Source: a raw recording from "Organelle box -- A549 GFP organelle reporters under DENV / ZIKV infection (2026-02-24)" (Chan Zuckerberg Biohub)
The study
Live human lung adenocarcinoma cells (A549), each well carrying one GFP-tagged organelle marker, were imaged in 3D every 6 h on a spinning-disk confocal under four conditions: two uninfected replicate wells, Dengue virus and Zika virus. Filming began a few hours after virus was added to the infected wells; no dose is given.

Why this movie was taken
It is one field of uninfected control well B1, one of 18 control fields with this marker, for comparison with Dengue (well C1) and Zika (well D1) fields. It was not chosen for what it shows. Left: GFP-tagged MAP4, a microtubule marker, as the archive's maximum projection, which may not span the cells' whole depth; gamma 0.7, fixed contrast, brightest parts can saturate. Right: label-free phase of the same field, one plane. Scale 0.352 µm per pixel. Only 4 frames, at 0, 6, 12 and 18 h after the first, so cells can move, divide or detach unseen between them. No correction for bleaching, drift or focus was added. Machine-predicted nucleus and membrane channels are not shown. Fields of one well may overlap and are not independent replicates.

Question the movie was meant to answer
Without virus, what do the cells and their MAP4-labelled microtubules look like over 18 h, as a baseline for the infected wells?

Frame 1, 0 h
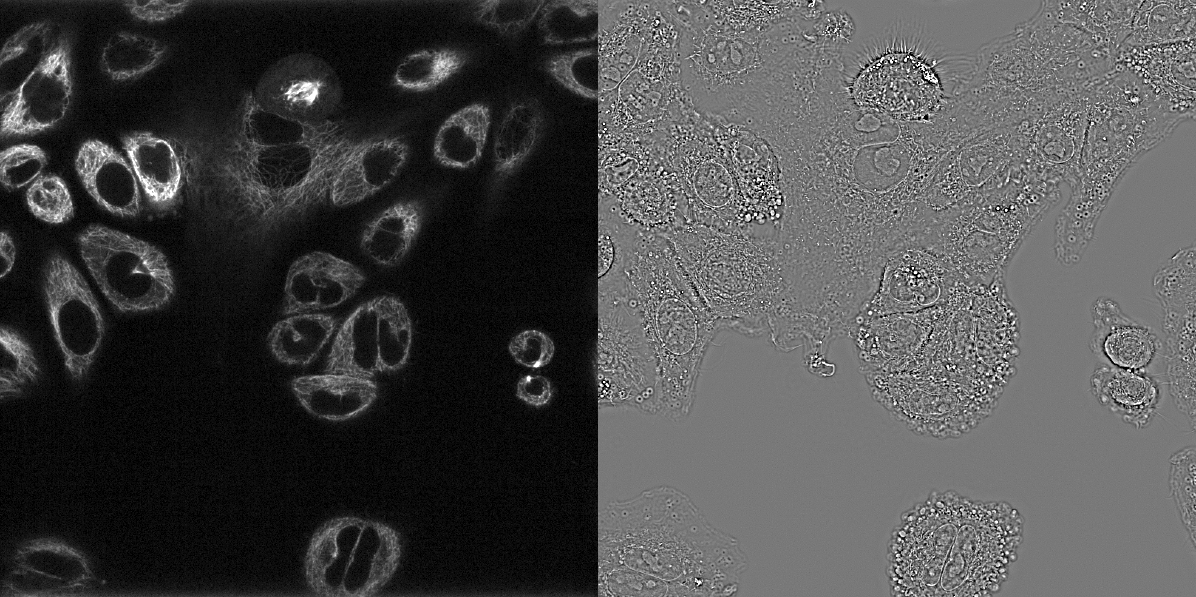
These A549 cells, a lung adenocarcinoma line with alveolar type II features, carry GFP on MAP4, a protein that binds along microtubules and stabilises them, so the signal reports the polymer lattice plus any unbound MAP4. In interphase, microtubules support cell shape, nuclear position and organelle transport. At mitosis they are rebuilt into a spindle, while CDK1 phosphorylation is known to weaken MAP4's binding [PMC7479186]. Dengue and Zika can reorganise the cytoskeleton [PMC10766649], so this virus-free well shows how much variation growth and division produce alone.

The population is attached and cycling. Most cells hold dense filament baskets around nuclei that exclude MAP4. In several, filaments run into clefts or across the nucleus, and one bright focus in a nuclear notch is probably a centrosomal array. One very large, flat cell spreads a sparser network around two abutting nuclei, so it may be multinucleate.

Beside it, a cell is in mitosis: it has rounded up on retraction fibres, its MAP4 is concentrated in a compact spindle, and a diffuse haze fills the cytoplasm, as expected if some MAP4 has come off microtubules. A small, rounded pair with bright foci on or near their facing sides are probably daughters finishing cytokinesis.

Most cells belong to one connected sheet, joined by thin lamellae that hold little MAP4, with a compact island and a flat two-nucleus sheet lying apart at the lower edge. About a third of the substrate is bare, leaving room to spread. MAP4 brightness differs between cells, probably reflecting expression and thickness.

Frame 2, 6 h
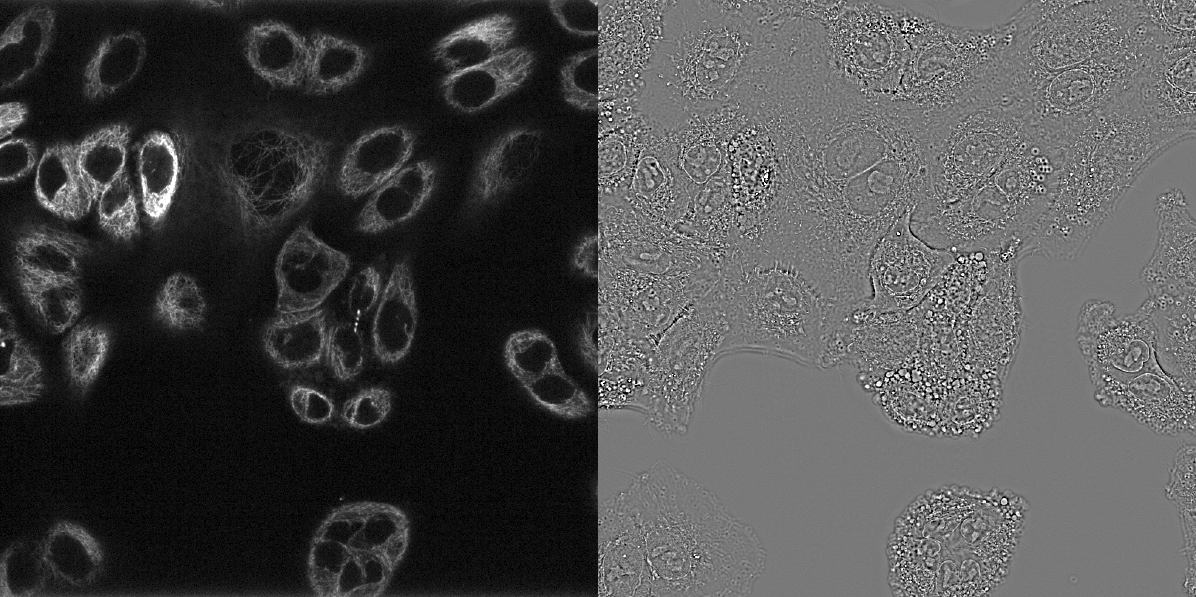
The population is completing divisions and returning its microtubules to interphase use. The mitotic cell has been replaced by two flattened neighbours, almost certainly its daughters: the compact spindle and cytoplasmic haze are gone, and MAP4 decorates filament baskets around each nucleus. This fits MAP4 rebinding as CDK1 activity falls at mitotic exit. The small rounded pair has also spread, still side by side, which strengthens the reading that they were daughters.

In the compact central cluster, a thin row of bright MAP4 spots joins two small cells, probably a late cytokinetic bridge of bundled antiparallel microtubules awaiting abscission. Below it, two small cells lie where one was, so that cell probably divided unseen. The lowest island has gone from two visible nuclei to five. Division probably contributes, but two cells dividing once would give only four, and the island runs out of view, so at least one nucleus probably moved in.

The large flat cell still holds two abutting nuclei in one sparse network, now with filaments crossing over them, which supports multinucleation. As cells spread, bare substrate falls from about 33% to 26% of the field. Other cells moved too far to pair confidently.

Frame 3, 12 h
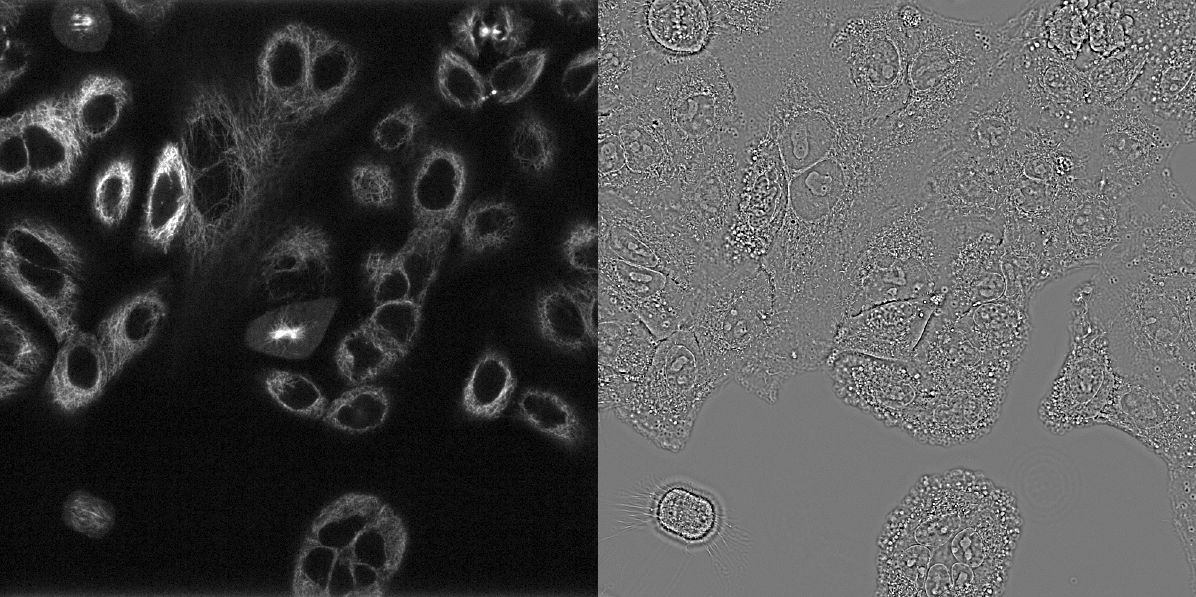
The population is still proliferating, and this frame catches cells at several stages of division. In the central cluster, one cell has replaced its interphase basket with two bright, closely spaced asters in an even cytoplasmic haze, probably prometaphase. It remains angular between its neighbours, so contacts may be limiting its rounding. At the upper edge, a fully rounded cell holds two bright MAP4 blocks split by a dark gap, half-spindles flanking a row of chromosomes visible in phase, so it is near metaphase. Both hazes again fit MAP4 partly released from microtubules.

Where two neighbours lay at 6 h near the upper edge, there are now four cells, so both probably divided. A blebbed pair with bright foci facing across a narrow cleft is in cytokinesis, while the flatter pair below is joined by a short row of MAP4 spots, probably a late bridge. The earlier row in the central cluster is gone, consistent with abscission.

An isolated cell has rounded on retraction fibres where a broad, flat sheet with two abutting nuclei lay at 6 h. It keeps a filament weave without a clear spindle, so it may be entering mitosis, just leaving it, or losing adhesion; a second cell may have left the field. The large flat cell still holds two nuclei, its filaments now fanning out to one side.

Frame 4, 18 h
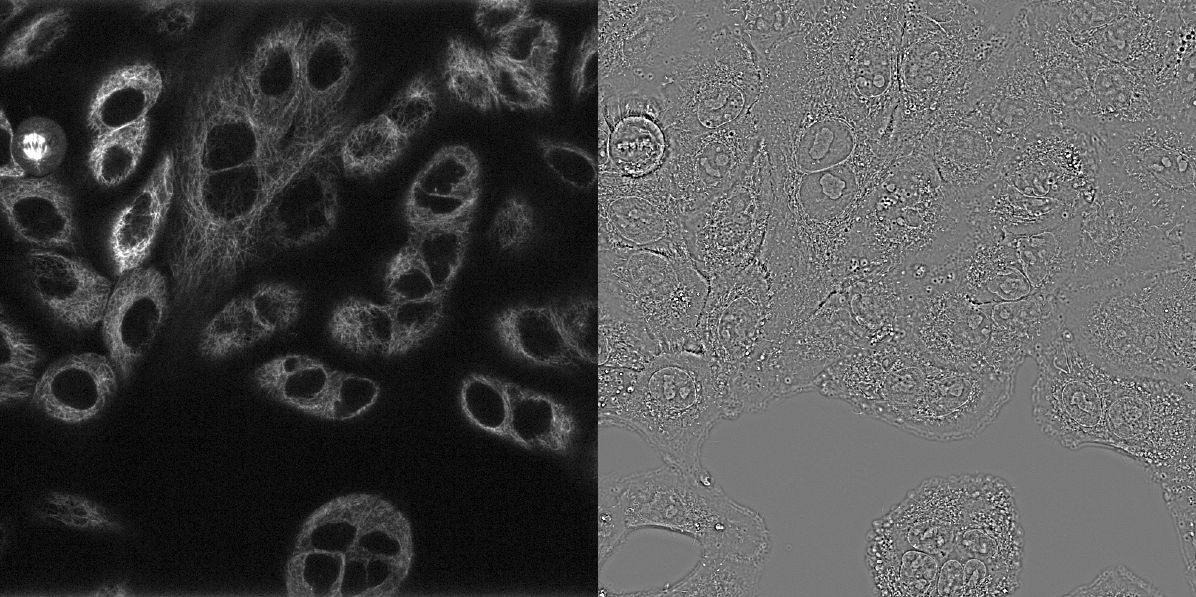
The population finishes the divisions caught at 12 h and closes much of the remaining gap. Near where the angular prometaphase cell lay, two abutting cells now hold interphase filament meshes, probably its daughters, so limited rounding did not visibly prevent division. The blebbed pair and its bridge-linked neighbours are now a cluster of about four flattened cells with no bright focus, consistent with completed cytokinesis.

The isolated rounded cell has gone. A thin, spread sheet with sparse filaments occupies its place, curves around a patch of bare substrate and now joins the main sheet. This favours mitotic exit or respreading over lasting detachment. A second MAP4 array at the sheet's lower edge suggests more than one cell, but they cannot be traced to it.

At the left edge, another rounded cell carries a bright spindle whose fibre bundles are interrupted by dark slits, matching a row of chromosomes in phase, so it is near metaphase. The large flat cell keeps two nuclei after 18 h, with no division seen.

The central and right-hand groups, about 25 µm apart at 0 h and 10 µm at 12 h, have met except at a lower notch, and bare substrate is down to about 15%. Without virus, strong MAP4 rearrangement thus accompanies division, while interphase baskets persist.

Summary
A549 cells use microtubules for interphase shape and transport, then rebuild them into spindles to divide. MAP4 follows this exchange because it binds the lattice. In most cells at every time point, MAP4 marks filament baskets around dark nuclei.

At 0 h, a rounded cell on retraction fibres holds a compact spindle in a diffuse MAP4 haze, and a small pair appears to be finishing cytokinesis. By 6 h, flattened neighbours with interphase baskets occupy both places, and a row of MAP4 spots suggests a late bridge. At 12 h, one angular cell and one rounded cell carry spindles, while two other pairs, probably from two cells seen at 6 h, appear to be in cytokinesis. An isolated cell has also rounded where a flat two-nucleus sheet lay. By 18 h, interphase cells lie near where the angular cell and the cytokinetic pairs had been, a spread sheet has replaced the isolated cell, and another rounded cell is near metaphase.

The haze fits partial MAP4 release, known from other work to follow mitotic phosphorylation. The other steady change is filling of the field: bare substrate falls from about 33% to 26%, 22% and 15%, and the central and right-hand groups meet by 18 h.

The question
The movie answers the question partly. All four frames show that, without virus, most cells keep filamentous perinuclear baskets, with wide variation in brightness, density and shape. Spindle-bearing cells appear at 0, 12 and 18 h, and probable cytokinesis at 0, 6 and 12 h. Rounding, diffuse MAP4 and bright foci therefore occur in uninfected cells and should not by themselves be read as viral effects. No widespread microtubule collapse is visible. Density rises throughout, so later infected frames need comparison at matched crowding.

The 6 h interval leaves mitotic duration, most lineages and any unseen loss unresolved. One field cannot give the variation between wells, and without an infected field it cannot show what virus changes.

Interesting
1. The large flat cell keeps two abutting nuclei for 18 h without a visible division. At 18 h each covers about 260 µm², against roughly 130-170 µm² in several measured neighbours. It may be a binucleate, perhaps polyploid cell in arrest or a slow cycle, after failed cytokinesis or fusion. I am fairly confident of two large nuclei, but not of arrest, and flattening also enlarges a nucleus. A membrane marker, DNA content, EdU and p21 staining would test this.

2. The lowest island goes from two visible nuclei to five by 6 h, then keeps five in view to 18 h while staying compact. It is cut by the edge of the field, so division and movement into view are mixed. It could be a tightly adherent clone or a multinucleate cell. I am unsure which. E-cadherin or membrane staining and imaging of the whole island every few minutes would separate these.

3. At 12 h, a spindle-bearing cell between neighbours stays angular while another rounds fully, yet two probable daughters lie near its place at 18 h. Contacts may restrict rounding, or the cell may be at an earlier stage. In other work, confinement that limits rounding can disturb spindle assembly and division [PMC7423972]. I am moderately confident of division but not of the cause. Rapid imaging in sparse and dense cultures, with spindle orientation and segregation errors scored, would test it.

